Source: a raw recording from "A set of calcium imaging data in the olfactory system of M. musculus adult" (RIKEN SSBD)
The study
Two-photon GCaMP imaging in living mice of sensory neurons, their axon terminals in glomeruli, and mitral/tufted cells, comparing activity during nasal airflow (natural breathing, artificial sniffing or continuous flow) and during odors at several dilutions.

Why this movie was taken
It is one trial of a benzaldehyde/valeraldehyde series under continuous or periodic airflow. This one is labelled benzaldehyde 1:100, continuous airflow; another file has the same caption. Odor, airflow and cell type (mitral/tufted cells, probably dendrites in glomeruli) are partly inferred from labels; the GCaMP variant is not recorded. Both panels show the same 509 x 24 µm strip, 0.66 µm per pixel. Top: fluorescence, gray, lightly smoothed. Bottom: dF/F against the mean of 47-52 s, blurred by 4 µm: black no change, red +30%, yellow +80%, white +150% or more, blue -25%, cyan -50%. There are 207 frames, 0.106 s apart, each the mean of 3 scans, covering 47.0-68.8 s of a 76 s recording. Stimulus times are not recorded; odor onset near 54 s is inferred from sampled trials of the series, and the odor may be pulsed. Detector offset was not subtracted, and motion and bleaching were not corrected. The narrow strip shows only part of the tissue.

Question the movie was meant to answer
Does the calcium signal change around odor delivery under continuous airflow, and if so where, when and in which direction?

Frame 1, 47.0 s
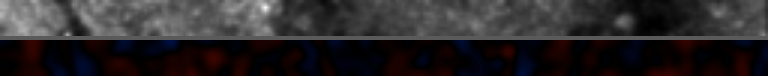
The strip probably crosses several glomeruli of the olfactory bulb, where mitral and tufted cells spread their apical dendritic tufts to receive input. In the mouse, sensory neurons expressing the same odorant receptor send their axons to the same few glomeruli and release glutamate there. Depolarization and spiking let calcium into the mitral/tufted dendrites, so GCaMP brightens. Periglomerular and short-axon cells inhibit both the axon terminals and these dendrites, so an odor can excite one glomerulus while it suppresses another. Many sensory neurons also respond to the mechanical force of airflow, and natural breathing therefore gives the bulb a rhythmic drive. Continuous flow should replace much of that rhythm with a steady input, and the trial asks whether benzaldehyde then raises or lowers calcium, and in which glomeruli.

For now the network appears to be at its pre-odor baseline. The labelled neuropil is finely mottled, as packed dendrites would be, and dark gaps interrupt it, probably vessels or unlabelled tissue between glomeruli. A small, bright rounded profile beside one gap could be a tufted cell body. Calcium departs only weakly from the baseline mean, up in some small patches and down in others, and no glomerulus-sized region changes as a unit. Such scatter fits noise or slight motion, though ongoing activity could contribute. Because this level is itself the reference, it cannot show how strongly airflow alone drives these cells.

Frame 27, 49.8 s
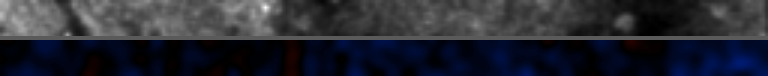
The network is still at its pre-odor baseline, with no sustained rise or fall in calcium. The labelled neuropil at one end of the strip, beyond the rounded profile, does swing as a unit: it dips by about 7 to 9% at 47.6, 48.4 and 49.8 s and rises by about 6 to 7% at 48.1, 48.7 and 49.4 s in between. Other territories stay within about 3 to 4%. That qualifies my earlier remark that no large region changes as a unit, but these weak swings reverse within a fraction of a second.

Brief bursts and lulls in ongoing mitral/tufted firing, or waves of local inhibition, could move dendritic calcium this way. Small movements in depth from heartbeat or breathing are at least as likely, since a single small bright spot contributes most to the swing and motion was not corrected. An odor response would therefore have to be larger, or outlast these sub-second swings, to count as excitation or suppression of a glomerulus.

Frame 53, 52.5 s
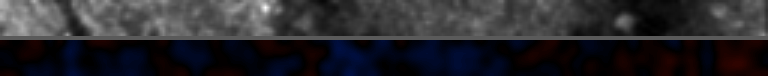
The network is still fluctuating around its pre-odor baseline, but the fluctuation is partly shared across the strip. After the dip at 49.8 s, dendritic calcium returns to near its mean, then sits slightly above it across much of the neuropil at 51.1 and 51.6 s. By 52.1 s most of the strip is back to a mixed pattern, while the neuropil beyond the rounded profile brightens as a unit, well below +30%. That rise has mostly faded by 52.5 s, when part of the central neuropil is slightly low.

The end region therefore swings in both directions, which makes its earlier dips less likely to be selective suppression. Mitral/tufted cells of one glomerulus share sensory input and are coupled through their dendrites, so spontaneous activity could make their tufts rise and fall together. The weaker strip-wide swing could reflect common drive or state, but slight movement in depth could produce both. None of it yet looks like a lasting odor response.

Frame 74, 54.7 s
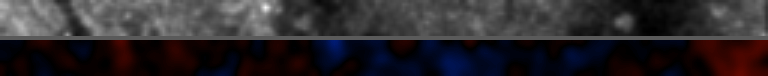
The network stays at its pre-odor baseline, with no sign yet that odor has reached these glomeruli. The neuropil beyond the rounded profile is slightly below its mean at 53.7 s, climbs to about +10% at 54.2 s, is back near +1% at 54.6 s and is up again by about 8% at 54.7 s. These rises are about the same size as the one at 52.1 s and reverse just as quickly, so mitral/tufted dendrites there are probably continuing their spontaneous swing, or the tissue is moving slightly. The inferred odor onset is near 54 s, but a response to new glutamate from benzaldehyde-sensitive axons would have to exceed or outlast such swings.

Much of the strip is slightly up at 54.4 s, by about 3% in the centre, and by 54.7 s the central neuropil has slipped about 2% below its mean while the end region is high. Lateral inhibition could lower the centre, but it has wandered this much throughout the baseline, so neither odor excitation nor suppression is shown.

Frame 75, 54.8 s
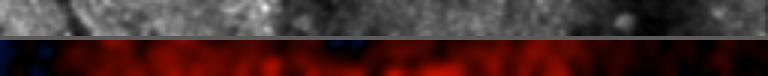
Dendritic calcium now jumps across most of the strip, the broadest rise so far. Within about 0.1 s the central neuropil goes from about 2% below its mean to about 10% above it, and the neuropil on the other side of the dark gap rises with it, from about +2 to +12%. The small rounded profile inside that gap joins in the same step. Mitral/tufted tufts in several glomeruli may be receiving glutamate together as benzaldehyde reaches their sensory neurons; at 1:100, an odor often recruits many glomeruli.

The neuropil beyond the other rounded profile falls from about +8 to +3% at the same moment, so its swings run independently of this rise. The far opposite end stays at baseline, so the rise is not uniform.

The jump is several times the baseline fluctuation of these two territories and affects both at once, which makes tissue movement an unlikely cause, though one frame cannot exclude it. The rise has to outlast this frame to count as odor excitation.

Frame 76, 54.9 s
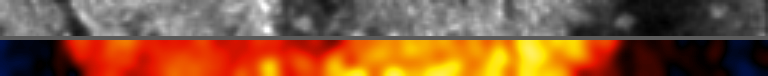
Mitral/tufted dendrites are now strongly excited, probably by benzaldehyde. In one more frame calcium climbs from at most about +30% to roughly +50 to +100% across the central neuropil, most strongly toward the rounded profile, and to about +30 to +55% beyond the dark gap. The rise outlasts and far exceeds the 54.8 s swing, so movement is no longer a likely main cause: the tissue texture stays recognisable while it brightens.

The active territory ends abruptly near the thin dark line on one side and near the rounded profile on the other. Neuropil beyond both limits stays near or slightly below baseline, as expected if certain glomeruli receive odor-driven glutamate and their neighbours do not. The steep rise suggests near-synchronous spiking bursts in many cells.

Small profiles inside the dark gap also brighten, so it holds labelled cells or dendrites, not just a vessel. The rounded profile itself does not join. The slight dips outside are too weak to show lateral inhibition.

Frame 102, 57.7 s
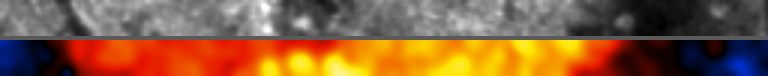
Mitral/tufted dendrites hold a strong excitation that is delivered in regular pulses: calcium in the central neuropil rises and falls about every 0.6 s. Its peaks decline from about +130% at 55.1 and 55.6 s to +108% at 56.3 s and +86% at 57.5 s, and its troughs from about +75% at 56.0 s to +56% at 57.2 s. No such rhythm preceded the odor, so the odor is probably pulsed within a steady airflow; in other work, mitral/tufted cells follow odor fluctuating at 2 Hz and faster [PMC9145232]. Across the dark gap, calcium pulses between about +25 and +45%, lagging the centre by about 0.1 s, as a separate glomerulus with its own receptors and circuit delays might. The shrinking central peaks suggest receptor adaptation or feedback inhibition; weaker delivery is also possible.

The rounded profile inside the gap reaches about +85% by 55.2 s, and its peaks then climb to about +95%, so that cell, perhaps a tufted cell, does not follow the central decline.

Beyond the thin dark line, calcium sinks slowly to about -5 to -10%. Beyond the other rounded profile it is lowest about 0.1 s after each central peak, near -10%, and back near baseline at each trough. Pulsed lateral inhibition would do this, though movement in depth is not excluded.

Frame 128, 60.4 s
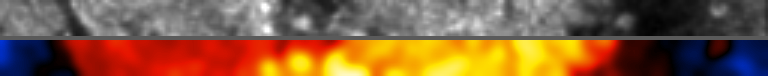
Mitral/tufted dendrites keep pulsing about every 0.6 s, so each pulse of input still re-excites the central glomeruli. Central peaks stay near +75 to +80% from 58.1 to 59.9 s and troughs near +50%. The early decline has therefore levelled off, as expected of partial adaptation or feedback inhibition reaching a balance with repeated input; GCaMP is also too slow for calcium to fall fully between pulses. Across the dark gap, calcium cycles between about +22 and +40%, its peaks slipping only a few percent. The rounded profile inside the gap stays highest relative to its baseline, with peaks near +97% and shallow troughs near +75%.

The neuropil beyond the other rounded profile keeps swinging against the centre, to about -9 to -11% just after central peaks and back toward baseline at troughs, reaching about +6% at 59.1 s. Inhibition that waxes with each pulse and relaxes between pulses would link the two. A breathing movement would have to fall into step with the odor, so it is less likely, but movement in depth tied to the pulses cannot be ruled out. Beyond the thin dark line, calcium stays about 5 to 10% low throughout, rippling weakly in step with the excited territories rather than against them.

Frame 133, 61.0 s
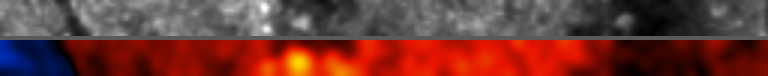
Mitral/tufted dendrites are losing their excitation quickly, probably because glutamate input and firing have dropped and pumps are clearing calcium. The central neuropil makes one more pulse peak near +75% at 60.5 s, then falls through its usual trough level of about +50% at 60.7 s to about +29% at 61.0 s. Neuropil across the dark gap falls with it, from about +36 to +16%. Both are now below every trough since the odor response began, so the odor pulses are probably ending; the next peak, due near 61.1 s, would test this. The rounded profile in the gap is still near +66%, having started to fall at the same time; a cell body, with less membrane per volume, would clear calcium more slowly.

The neuropil beyond the other rounded profile swings from about -14% just after the last peak to about +11%, higher than in the earlier gaps between pulses. Release from lateral inhibition with a small rebound would explain this, though movement in depth remains possible because a small spot appears there. Beyond the thin dark line, calcium stays about 9% low, with no such release.

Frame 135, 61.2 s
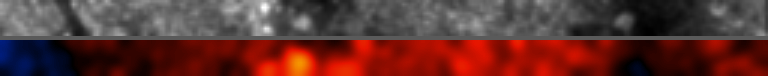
Mitral/tufted dendrites miss their next pulse. Calcium in the centre should have peaked again near 61.1 s had the 0.6 s rhythm continued; instead it falls from about +29 to +22%, and the neuropil across the dark gap from about +16 to +10%. Little glutamate input or spiking now opposes clearance, so the pulsed odor has very likely ended or paused. GCaMP unbinds calcium slowly, so firing probably dropped before the signal shows it.

The rounded profile in the gap declines too, from about +66 to +53%. It shares the decay but loses proportionally less, which fits slower clearance in a cell body; longer firing could look the same.

Beyond the other rounded profile, calcium holds near +12%. It no longer dips as it did after each pulse, as expected if the inhibition driven by the excited glomeruli has stopped, but a change in focal depth could also hold it up. Beyond the thin dark line, calcium remains below baseline but is slightly less depressed, a change too small to establish release from inhibition.

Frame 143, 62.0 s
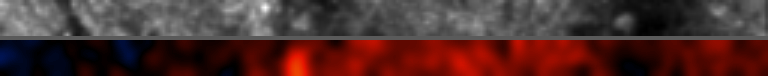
Mitral/tufted dendrites settle after their rapid calcium loss, with no further pulse, which strengthens the case that the odor has ended. Neuropil across the dark gap falls from about +8 to +3%, near baseline, with a few patches slightly below. Central neuropil is already flat, within a few percent of +20% from 61.3 s. The two therefore part ways: calcium that was simply still being cleared should keep falling, so residual glutamate input or afterdischarge probably sustains the centre.

The rounded profile in the gap drops smoothly from about +48 to +32%. Its fall began with that of the centre but runs about three times more slowly, so slower calcium clearance in a cell body remains a good explanation; firing that tapers off in that cell would look similar.

Beyond the thin dark line, the below-baseline signal shrinks from about -6 to -2%, as waning inhibition would predict. Beyond the other rounded profile, calcium stays at about +10 to +14%, so this is more than a momentary swing. A rebound after release from inhibition would fit, but a lasting focal shift remains possible.

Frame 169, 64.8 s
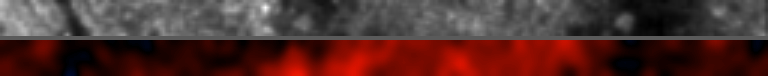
Mitral/tufted dendrites in the central territory settle at a raised calcium level. Their signal stays near +17 to +22% from 62.1 to 64.8 s without a clear downward trend. Calcium left over from earlier firing should keep shrinking, so some ongoing drive is likelier: residual benzaldehyde on the receptors, or afterdischarge sustained within the glomeruli. A slow shift in focus could also contribute. The rounded profile in the gap finishes its decay, from about +32% to near +23% by 62.8 s, and then stays close to the central level.

Beyond the thin dark line, calcium recovers steadily from about -2% and overshoots to about +8% by 64.8 s. Bleaching cannot reverse like that, so waning lateral inhibition gains support, perhaps with a slow return of background activity, though slow movement could look the same. The neuropil across the dark gap creeps up too, from about +1 to +5%. Beyond the other rounded profile, the roughly +10% signal falls to about +4% by 62.5 s and then fluctuates around +5%. Most of any rebound there was brief, and a lasting focal shift becomes less likely.

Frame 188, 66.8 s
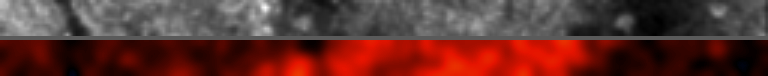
Mitral/tufted dendrites in the central territory are slowly being re-excited, so my earlier description of calcium settling there now looks wrong. Their signal hovers near +18 to +23% to 65.7 s, then drifts up to about +26% by 66.8 s. Passive clearance of odor-evoked calcium cannot produce a rise, so some drive probably persists or is returning. Residual benzaldehyde, afterdischarge within the glomeruli, or airflow-driven input as inhibition wanes could supply it. New odor pulses are unlikely, since the onset at 54.9 s was far steeper and larger and the 0.6 s rhythm is absent.

Neuropil across the dark gap also climbs, from about +5 to +9%, and neuropil beyond the thin dark line sits at about +8 to +11%, so a weak common drive may add to the central one. Stable tissue texture makes sideways movement a less likely main cause, though slow focal drift remains possible.

The rounded profile in the gap touches about +35% at 66.1 s but falls back at once. Beyond the other rounded profile, calcium only flickers between about baseline and +15%, with no renewed suppression.

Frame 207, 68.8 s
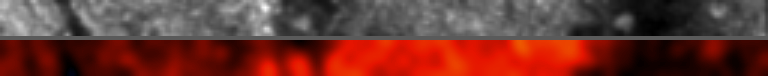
Mitral/tufted dendrites in the central territory gain calcium again, so their late re-excitation continues. Their signal holds near +25 to +28% until 68.2 s, then steps to about +30 to +32%, with the highest patches toward the other rounded profile. The neuropil across the dark gap rises more weakly to about +12%, and the neuropil beyond the thin dark line to about +10 to +12%, so three territories drift up together, most strongly in the centre. That strengthens my suggestion of a weak common drive, perhaps steady airflow input returning as inhibition wanes, added to residual benzaldehyde or recurrent activity in the central glomeruli. Slow focal drift is not excluded. The rounded profile in the gap flickers around +25 to +35% without a clear trend.

The end region's rise at 67.1 s reverses by 67.4 s, so it is not a response.

For this trial, calcium rises strongly from 54.8 s in the centre and across the gap, pulses about every 0.6 s until 60.5 s, then drops steeply. Both ends fall about 5 to 10% below baseline meanwhile and recover after the pulses stop. That pattern fits surround inhibition, which calcium imaging alone cannot prove.

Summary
Mitral and tufted cells gather sensory input in glomerular tufts, where glutamate from receptor-specific axons drives depolarization and calcium entry, while local interneurons limit that drive. From 47.0 to 54.7 s the dendrites only fluctuated weakly, partly together. At 54.8 s calcium began to rise in two adjoining territories, the centre and the neuropil across the dark gap, probably separate glomeruli recruited by benzaldehyde, and by 54.9 s it had jumped. It then pulsed about every 0.6 s, ten times. Central peaks fell from about +130% to +80% by 58.1 s and then held, with troughs near +50%; the neighbour cycled between about +22 and +45%, roughly 0.1 s later. Both ends sank about 5 to 10% below baseline; the end beyond the other rounded profile swung almost opposite to the centre. The last peak came at 60.5 s, and calcium then fell steeply, probably as the odor pulses ended. The neighbour returned to near baseline by 62.0 s, whereas the centre stayed near +20% and climbed to about +32% by 68.8 s.

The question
Yes, for the change itself. Calcium increases strongly in the centre and across the gap: absent at 54.7 s, beginning at 54.8 s, strong at 54.9 s and pulsing until 60.5 s. The fall from 60.6 to 61.3 s and the raised centre at 68.8 s are also clear. The 0.6 s rhythm is absent before and after, so it probably comes from pulsed odor rather than from airflow; in the rat, continuous odorless airflow likewise induced no slow bulbar rhythm [PMC3027679]. A companion trial with periodic airflow already pulses at 0.6 s before the odor, as airflow-driven input would. Decreases at both ends are small but recur in the repeat trial, so chance movement is an unlikely sole cause; inhibition itself was not measured. Linking the rise to benzaldehyde rests on an inferred onset. With no airflow-off period, the movie cannot show what level continuous airflow itself sustains.

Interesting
1. The end region beyond the other rounded profile dips about 0.1 s after each central peak, recovers between pulses, and overshoots to about +10 to +14% from 61.0 to 62.0 s. Dips, opposite phase and overshoot all recur in the repeat trial. Lateral inhibition with rebound could explain this. The timing is fairly sure, the mechanism is not. A calcium-insensitive reference label, then GABA receptor block, would test it.

2. The rounded profile in the gap, possibly a tufted cell, rises with the surrounding territories, keeps its peaks near +90 to +97% while the centre's shrink, then decays about three times more slowly (time constant about 0.6 s against 0.2 s). It may clear calcium slowly or keep firing. The timing is moderately sure, cell identity is not. Targeted electrical recording with imaging would test it.

3. After the odor response, the centre, its neighbour and the end beyond the thin dark line all drift upward, most in the centre, from about +20% at 65.3 s to +32% at 68.8 s. The repeat trial shows a similar drift. Residual odor, recurrent activity or returning airflow drive could cause it, and slow focal drift is not excluded. Imaging axon terminals alongside tufts, longer, with odor measured at the nose, would separate them.

